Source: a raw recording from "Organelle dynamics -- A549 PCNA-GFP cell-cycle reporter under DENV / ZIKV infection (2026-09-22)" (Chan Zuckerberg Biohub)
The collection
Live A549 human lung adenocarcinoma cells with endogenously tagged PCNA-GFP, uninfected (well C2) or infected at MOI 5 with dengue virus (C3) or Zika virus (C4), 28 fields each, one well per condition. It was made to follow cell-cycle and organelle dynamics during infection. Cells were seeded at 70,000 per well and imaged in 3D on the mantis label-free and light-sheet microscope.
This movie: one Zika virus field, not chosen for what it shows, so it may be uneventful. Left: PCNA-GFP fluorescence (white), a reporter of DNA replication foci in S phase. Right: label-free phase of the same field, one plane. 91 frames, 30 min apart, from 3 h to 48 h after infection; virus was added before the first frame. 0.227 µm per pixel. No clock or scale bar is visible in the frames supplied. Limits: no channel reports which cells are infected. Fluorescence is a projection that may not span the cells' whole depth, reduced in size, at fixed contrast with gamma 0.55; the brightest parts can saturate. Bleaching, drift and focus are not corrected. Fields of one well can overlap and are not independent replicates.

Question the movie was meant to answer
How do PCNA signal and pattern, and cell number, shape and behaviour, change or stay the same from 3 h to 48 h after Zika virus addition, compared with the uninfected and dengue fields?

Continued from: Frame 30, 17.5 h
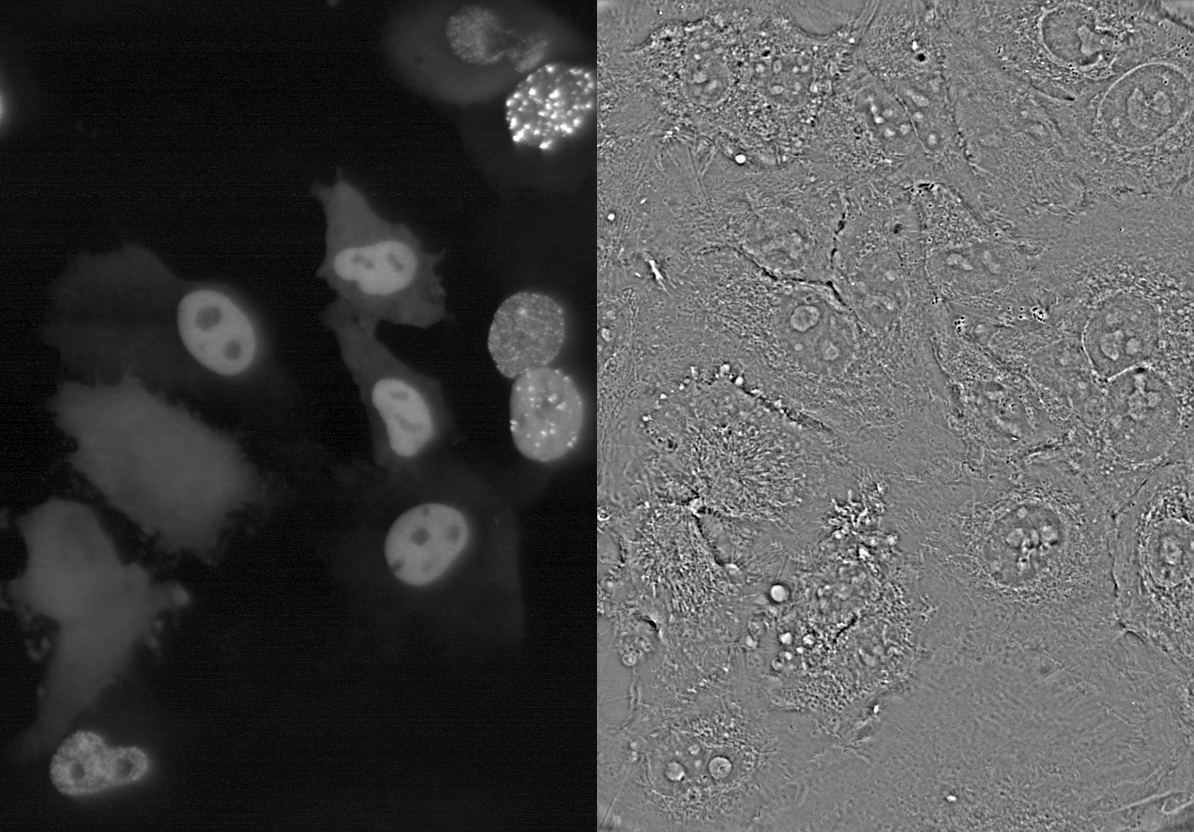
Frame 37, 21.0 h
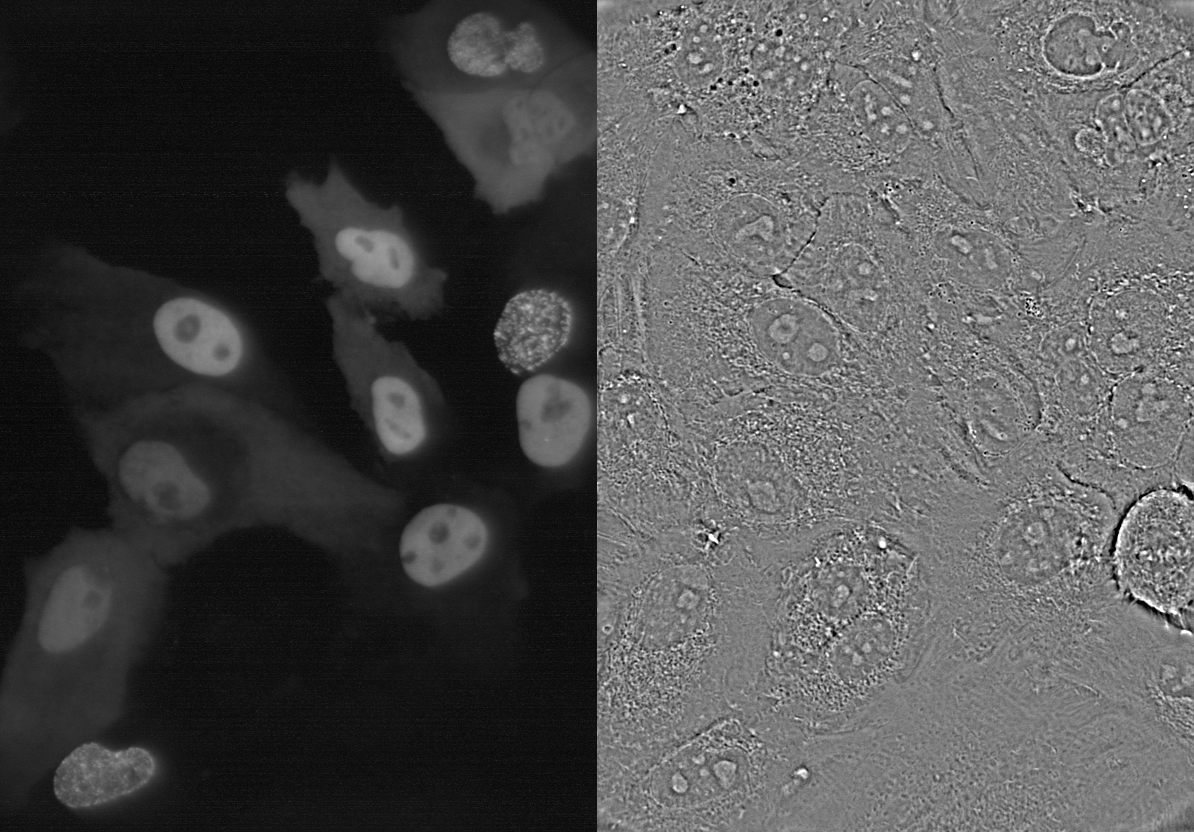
The cells keep passing through S phase and mitosis into G1, but one division looks faulty. The daughters of the large lobed cell rebuild their nuclei: PCNA is almost uniform at 18.0 h, faintly nuclear by 18.5 h and smooth around dark nucleoli by 21.0 h, as import resumes and both cells spread. Beside the upper daughter's nucleus, a rounded zone of cytoplasm is poor in PCNA from 18.5 h and holds about half the surrounding level by 21.0 h. Organelles gathering there after mitosis could exclude PCNA, and so could a Zika-remodelled ER compartment.

The bright upper-right nucleus loses nearly all its late-S foci by 18.0 h, and by 19.0 h its PCNA fills the retracting cell, so its G2 was only about 1 h. It is two blebbing daughters by 19.5 h. Their nuclei re-form side by side by 21.0 h, one of them split into several lobes, which suggests abnormal chromosome segregation or nuclear reassembly.

In the right-hand pair, the lower nucleus keeps a few foci until about 20 h, so its S phase lasted up to about 16 h. The upper nucleus gains coarse interior and rim foci, suggesting mid S. An unlabelled right-edge cell rounds up at 21.0 h, probably in mitosis. The lower pair sheds its vesicles again, arguing against irreversible injury.

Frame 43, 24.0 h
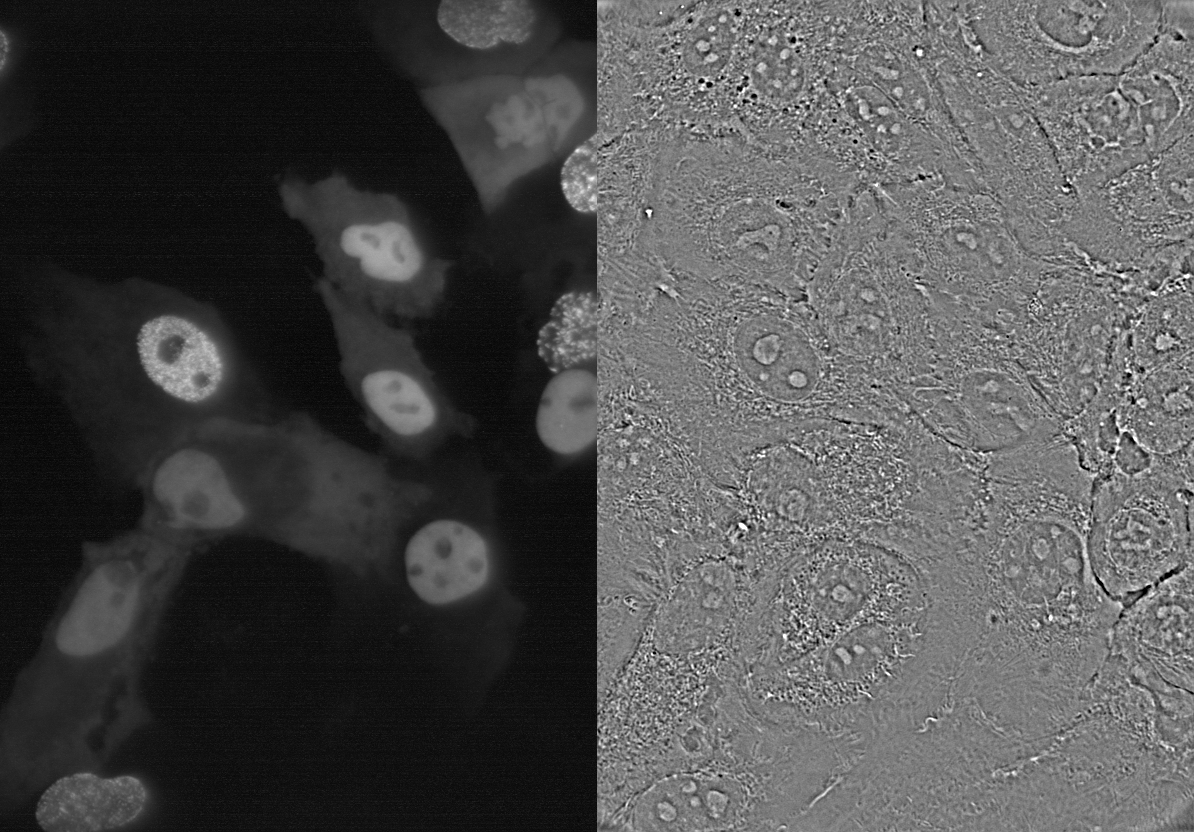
A centrally placed labelled cell passes from G1 into S phase. Its nucleus holds smooth PCNA at 21.0 h, becomes faintly mottled at 21.5 h and carries bright, clustered foci by 22.0 h, so clamps probably load as origins fire. By 24.0 h the foci are finer and more evenly spread, the same early progression the right-hand pair showed. S-phase entry is therefore still possible nearly a day after virus addition, though this cell's infection status is unknown.

The rounded right-edge cell is two round daughters by 21.5 h and flattens from 22.0 h, so anaphase and cytokinesis are prompt. In the right-hand pair, the upper nucleus keeps coarse foci about 20 h after starting S, an unusually long replication. Its partner stays smooth, probably in G2 for about 4 h.

The upper daughter of the large lobed cell keeps its PCNA-poor zone, and by 24.0 h the side of its nucleus facing the zone is flattened or slightly hollowed, so something there may be pressing on it. In the upper-right daughters, one nucleus stays split into lobes as its cell spreads, making abnormal segregation or nuclear reassembly likelier.

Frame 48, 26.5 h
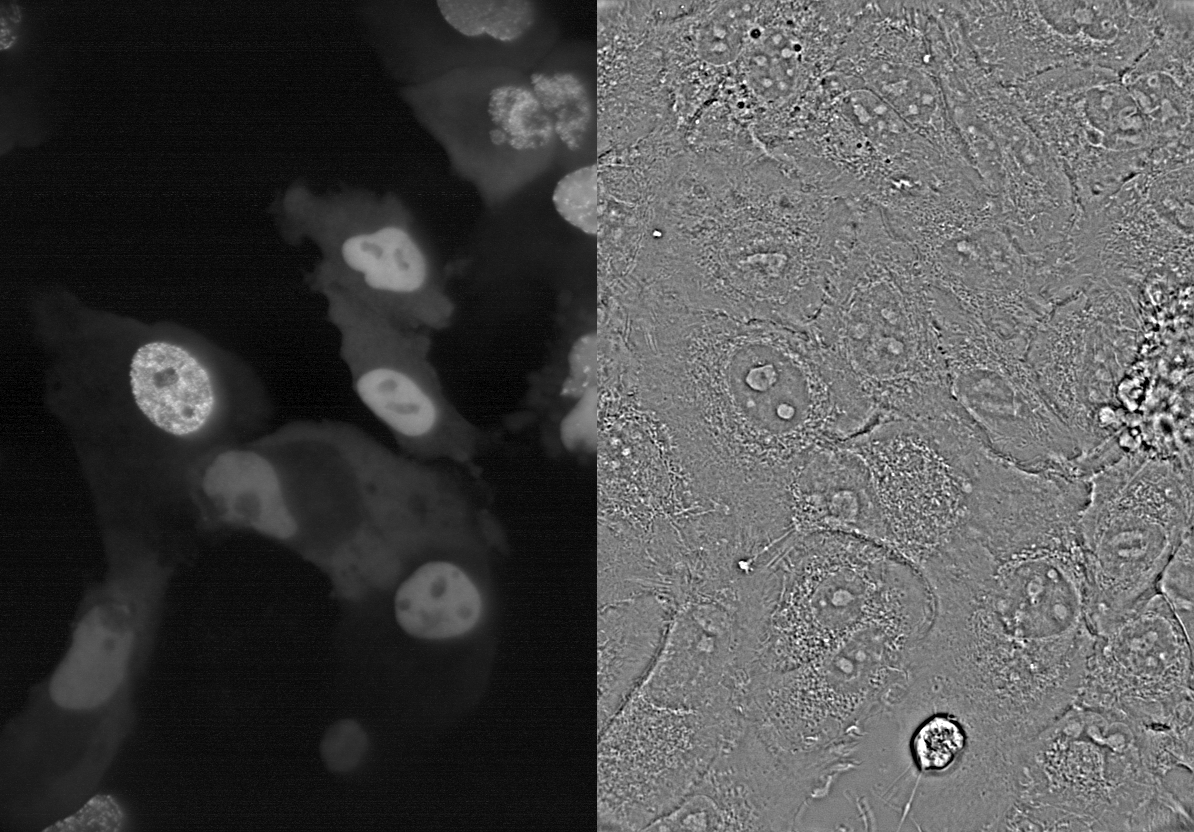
The first clear signs of death appear, in two places. By 24.5 h a weakly labelled cell at the lower edge is a mass of blebs. It shrinks to a rounded body with a trailing strand by 25.5 h and does not respread by 26.5 h, which suggests apoptosis. The right-hand pair looks intact at 26.0 h but is blebbing violently by 26.5 h, with ragged cytoplasm. PCNA remains concentrated in both nuclei, so death is likelier than mitosis. Their simultaneous collapse reopens the possibility of one binucleate cell, which I had disfavoured. The upper nucleus still had foci at 26.0 h, so replication was probably never completed. Zika virus could contribute, but infection status is unknown.

Both upper-right sister nuclei gather foci from about 25 h, so they probably enter S about 5.5 h after their division despite the lobed shape of one. A small separate PCNA body beside the lobed nucleus may be a micronucleus, strengthening the missegregation reading. The right-edge nucleus below them loses its coarse foci by about 26 h but keeps scattered dots, so it is probably near the end of S.

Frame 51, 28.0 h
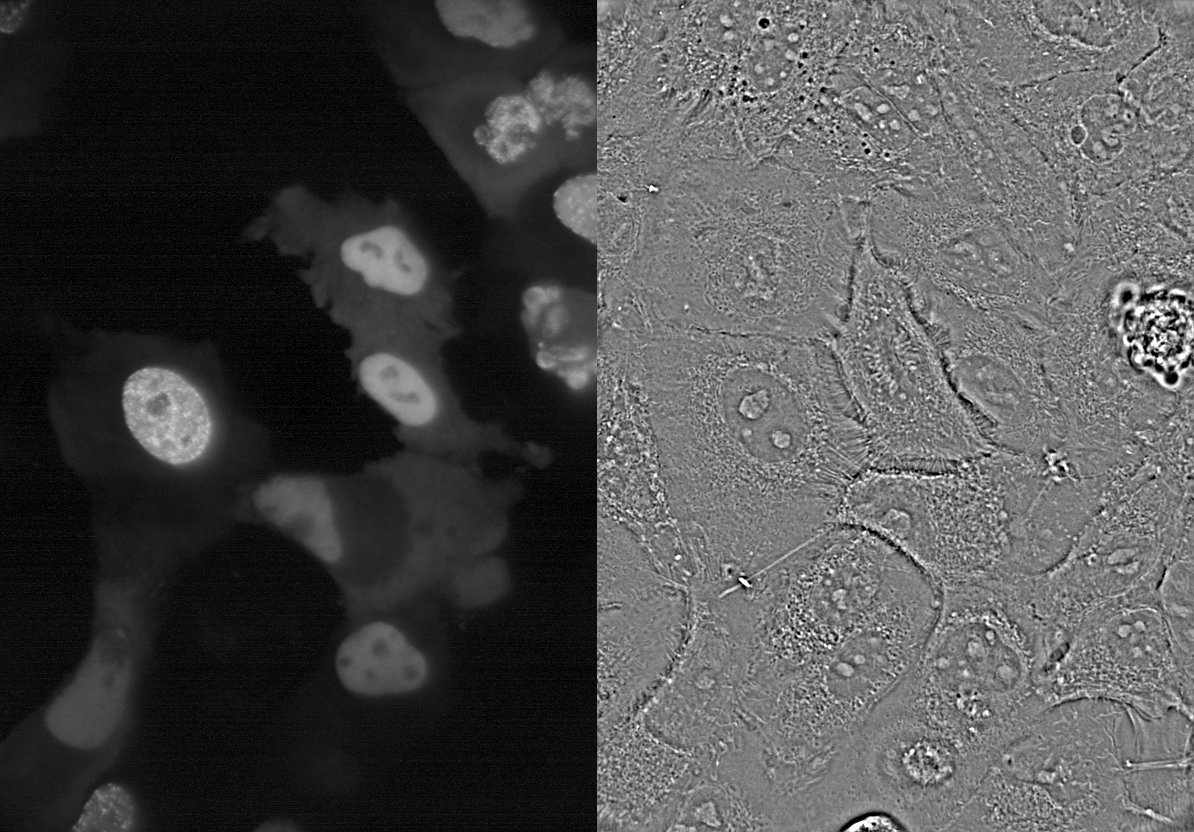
The right-hand pair completes its collapse, confirming death over mitosis. It contracts into one compact, blebbed body by 27.0 h and does not respread; by 28.0 h its PCNA lies in clumps and rounded blebs with no intact nuclear outline, consistent with apoptosis. The lower-edge corpse loses its refractile outline and nearly all its PCNA, through leakage or by leaving the focal plane.

The upper daughter of the large lobed cell may be showing an infection-related change. The PCNA-poor zone beside its nucleus has widened from roughly 10 µm at 21 h to about 14 µm, and the nucleus is now bent into a crescent around it. In other human cells Zika virus builds an ER-derived compartment beside the nucleus, around the centrosome (PMC13517270). Ordinary organelles gathered there could look similar, and the zone arose just after mitosis, when organelles regroup anyway.

Cycling continues: foci persist in the left-centre nucleus about 6 h into S, and the cropped top nucleus turns smooth, probably entering G2 about 12 h after starting S. An unlabelled central cell abruptly retracts on adhesion fibres by 28.0 h and its nucleoli fade, perhaps entering mitosis.

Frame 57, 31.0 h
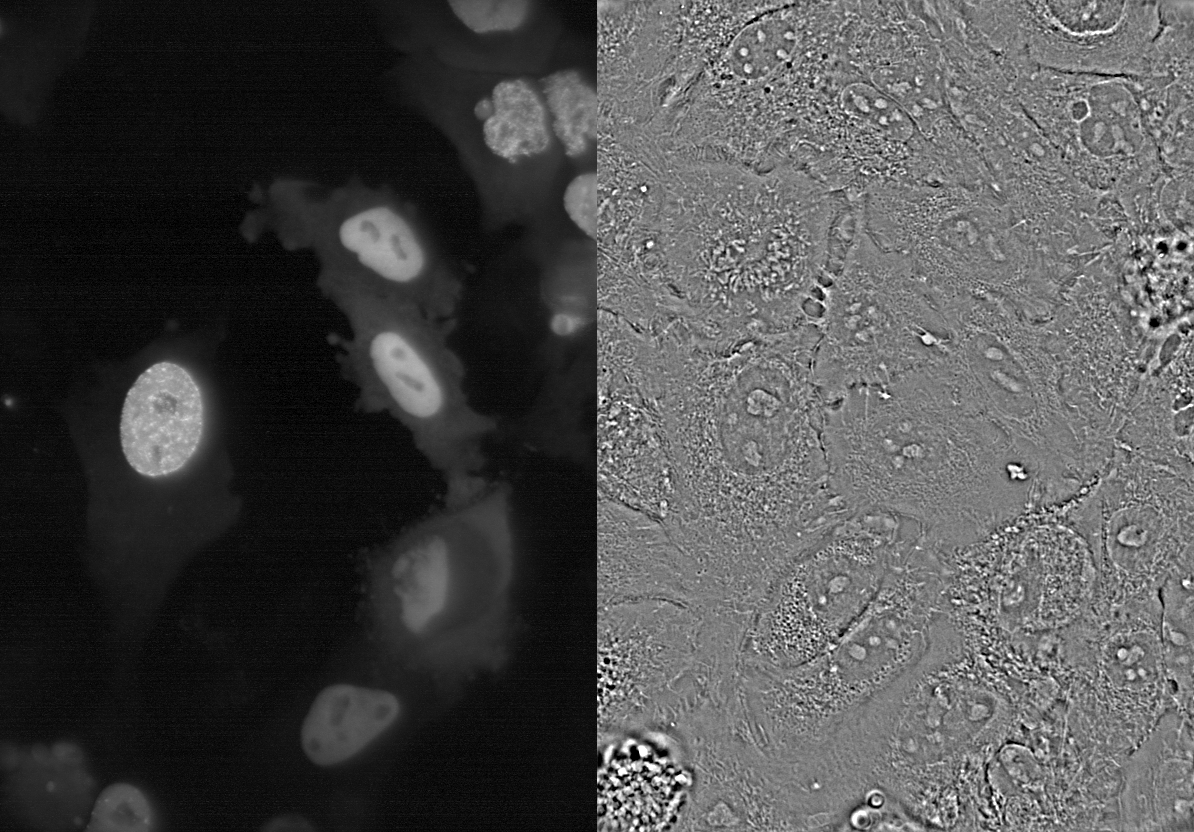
The upper daughter of the large lobed cell keeps its deformed nucleus, which strengthens the case for a perinuclear compartment pressing on it. The rounded, PCNA-poor zone has now lasted about 12 h and stays against the crescent as the cell draws in and moves, making chance overlap by another cell unlikely. The nucleus's outer side also folds into lobes. A Zika-remodelled ER compartment fits this, but a displaced ordinary organelle mass remains possible.

The retracted unlabelled cell was in mitosis: it is two halves joined by a narrow bridge at 28.5 h and largely flat by 29.0 h, so division still proceeds quickly.

The smooth labelled cell at the lower left, the other daughter of the lobed cell, is probably dying. By 30.5 h it becomes a vesiculated, blebbed body with dim PCNA and no clear nucleus, about 13 h after it was born. The right-hand corpse loses most PCNA by 31.0 h and its refractile outline breaks up, suggesting membrane rupture.

The left-centre nucleus is still replicating after 9 h, with foci now along its rim, suggesting mid S.

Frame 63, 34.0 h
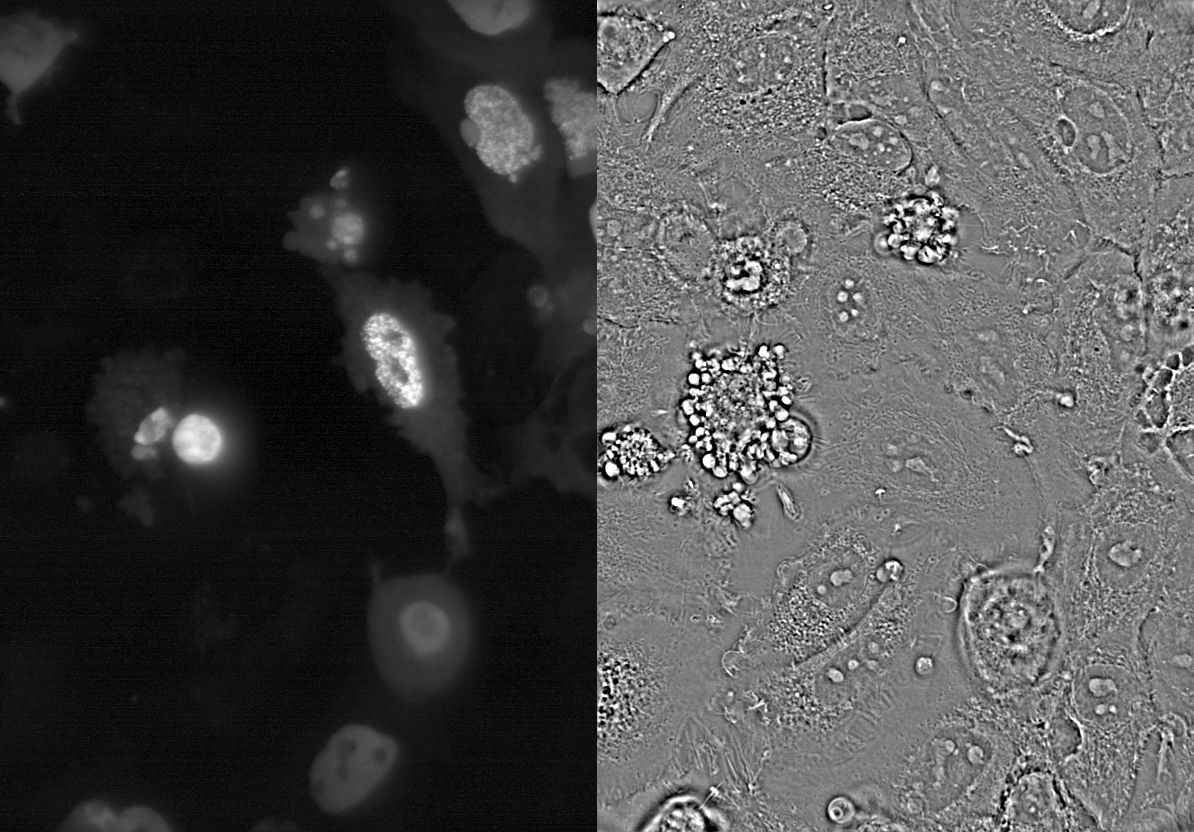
Death becomes frequent and hits cells at different cycle stages. An unlabelled cell with a dense perinuclear ring of granules balloons into blebs by 31.5 h and shrinks without respreading. An unlabelled left-edge cell blebs by 33.0 h. The upper central nucleus, smooth until 33.0 h, is condensed and shedding fragments by 33.5 h, as in apoptosis. The left-centre nucleus had gradually lost most PCNA foci by 33.5 h, about 11 h after starting S, but without the coarse late pattern other nuclei showed, so whether it finished replicating is unclear. By 34.0 h it is one compact bright body plus fragments in a blebbing cell.

The crescent-nucleus cell blebs by 32.0 h, about 14 h after its division and soon after its sister, then becomes a smoother, rounded body. Its small nucleus still has an outline and PCNA fills the cytoplasm, suggesting injury over mitosis.

In the lower central nucleus, clamps load into bright foci by 33.0 h, so S-phase entry continues beside dying neighbours. Uninfected fields at this time hold mostly intact, dividing cells with an occasional corpse, so viral killing is plausible. Infection is unmarked, however, and Zika does not always kill A549 cells: after low-dose infection, wild-type cells kept their confluency for 6 days (PMC7349056).

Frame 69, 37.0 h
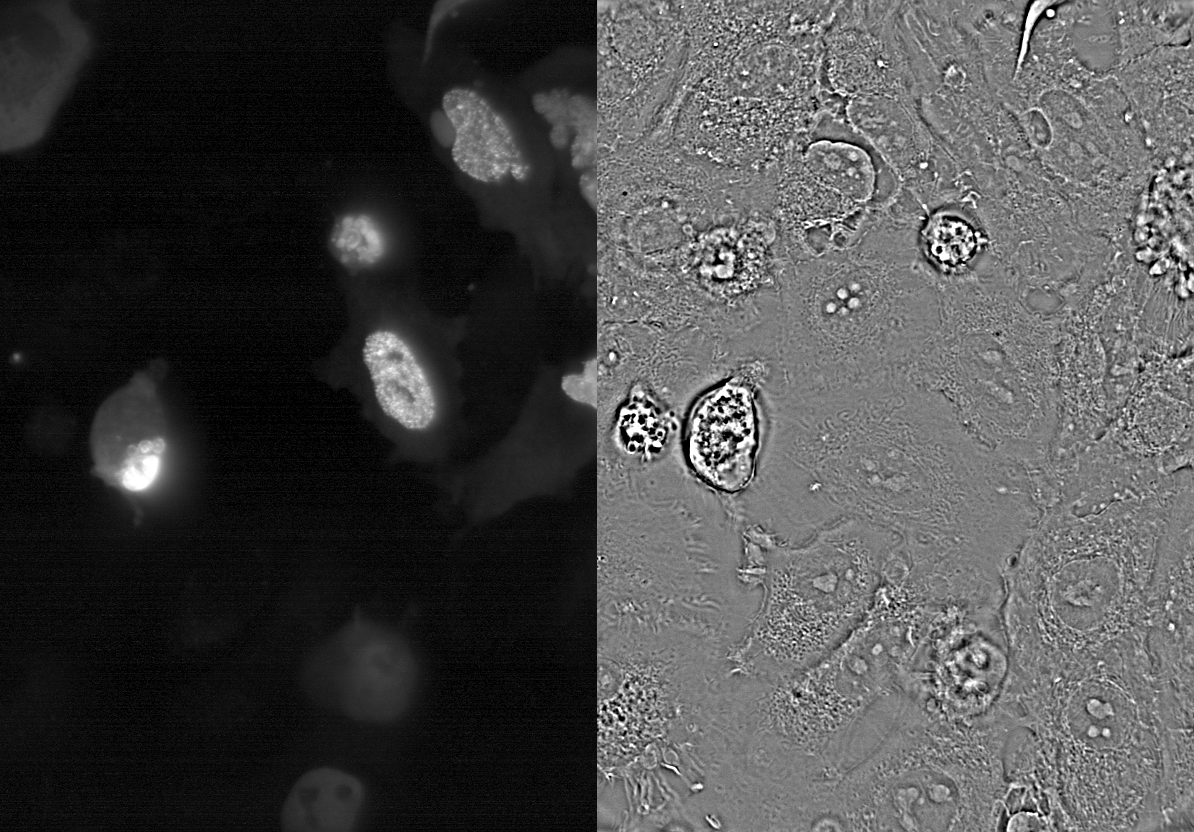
The dying cells now diverge. The left-centre cell stops blebbing between 34.5 and 35.0 h and becomes a smooth-edged oval, with its condensed nucleus and fragments gathered at one end. PCNA still fills its cytoplasm at 37.0 h, so its membrane probably still holds. The upper central cell scatters PCNA into blebs at 34.5 h, then contracts into a small round corpse, as in apoptosis. The crescent-nucleus cell instead loses its sharp refractile edge by 35.0 h. By 35.5 h its nuclear PCNA outline fades and its total PCNA drops by about a third, reaching about half by 37.0 h. Leakage through failing membranes would explain this, suggesting a more lytic death, although focus could contribute. A right-edge cell, probably the one whose labelled nucleus lies at the margin, is newly blebbing at 37.0 h.

Replication persists beside them. The lower central nucleus's clustered foci become finer and more even over 4 h, the usual early-S progression. The lobed upper-right nucleus also stays in S, about 12 h after its foci appeared, while its attached micronucleus-like body remains smooth, so it is probably not replicating in step.

